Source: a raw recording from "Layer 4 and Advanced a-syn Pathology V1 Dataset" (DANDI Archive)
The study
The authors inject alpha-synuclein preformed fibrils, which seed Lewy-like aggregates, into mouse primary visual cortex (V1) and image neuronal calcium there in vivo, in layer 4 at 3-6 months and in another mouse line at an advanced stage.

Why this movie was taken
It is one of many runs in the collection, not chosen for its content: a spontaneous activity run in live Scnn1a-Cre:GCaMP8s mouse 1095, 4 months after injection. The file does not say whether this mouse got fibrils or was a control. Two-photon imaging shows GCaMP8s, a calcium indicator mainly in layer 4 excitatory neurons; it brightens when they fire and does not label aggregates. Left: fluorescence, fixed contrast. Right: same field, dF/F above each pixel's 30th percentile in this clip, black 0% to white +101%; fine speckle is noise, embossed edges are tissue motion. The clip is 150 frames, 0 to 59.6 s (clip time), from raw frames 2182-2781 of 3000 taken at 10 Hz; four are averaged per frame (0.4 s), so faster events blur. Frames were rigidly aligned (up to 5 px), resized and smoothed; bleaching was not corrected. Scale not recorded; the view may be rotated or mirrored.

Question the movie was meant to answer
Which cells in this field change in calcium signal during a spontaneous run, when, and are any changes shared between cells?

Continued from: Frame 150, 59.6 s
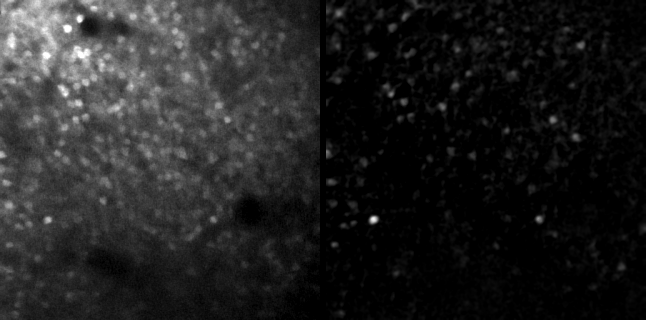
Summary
Layer 4 excitatory neurons combine thalamic and recurrent excitation with local inhibition. Spiking admits calcium, so GCaMP8s brightens and then dims as calcium clears. For most of this minute a small, changing subset was active while most somata stayed near baseline. Loose, staggered recruitments followed near 7.6 and 12.8 s. A lower-right neuron brightened at 16.4 to 16.8 s and stayed high to about 23 s, probably through repeated spiking. After near silence at 27.2 to 28.8 s, layer 4 entered one sustained shared episode: raised neurons went from one at 28.8 s to about 20 at 29.6 s and 36 at 32.0 s, stayed near 30 until 36 s, and fell to four by 40 s. A different set followed, in which the two cells that had dominated the first seconds, one upper left and one lower left, were both strong again by 44.4 s. A brief recruitment near 55.2 s and a right-sided burst at 57.2 s came last. Diffuse signal rose and fell repeatedly. Some jumps came with brain movement, but others left the quiet somata unchanged and probably include axonal and dendritic activity.

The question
The movie answers much of this. Individual cells change, and when is clear: the lower-right neuron at 16.4 to 23 s, an upper-left neuron at the top of the scale from 30.4 to 38.8 s, the right-sided neuron at 57.2 s, and a lower-left neuron active at 0 to 16 s and from 44 s. Some changes are shared. From 29.2 to about 39.6 s, some 38 neurons were raised together; about half began within the first 0.8 s, and most faded between 36 and 40 s. The same somata are visible before and after, and quiet neighbours keep their pattern, so a focus shift does not explain it. A smaller case is 55.2 to 55.6 s. Diffuse jumps at 21.6, 26.4 to 26.8 and 49.6 s are confounded by movement. Most somata never joined, so there was no field-wide volley. Treatment effects cannot be judged.

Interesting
1. The ten-second episode starts from near silence and ends almost together, and another spontaneous run from the same mouse shows a comparable one of about 13 s. A change in arousal, gaze or movement could set it. Elsewhere, layer 4 excitatory cells responded little to running in darkness (PMC5030095), so visual input may matter. I am fairly sure of the pattern, unsure of the cause. Pupil, gaze and running records, in light and in darkness, would separate these.

2. The early strong upper-left and lower-left neurons are distant, yet both were active at the start, low from about 17 to 43 s and active again from 44 s. The upper-left cell's upper neighbour partly follows it. They may belong to one ensemble or share thalamic input. Confidence is moderate for the pattern, low for the cause, since slow co-variation in one minute can be chance. Longer recordings would show whether it recurs, and single-cell photostimulation could test connection.

3. A group of somata beside the upper-left dark gap stays bright in raw fluorescence yet usually shows little dF/F. They may express more indicator, or have raised resting calcium or steady firing hidden by the baseline. Confidence is moderate for the pattern, low for the cause. A calcium-independent co-label, lifetime imaging of a suitable indicator, and later phospho-synuclein staining could separate these.

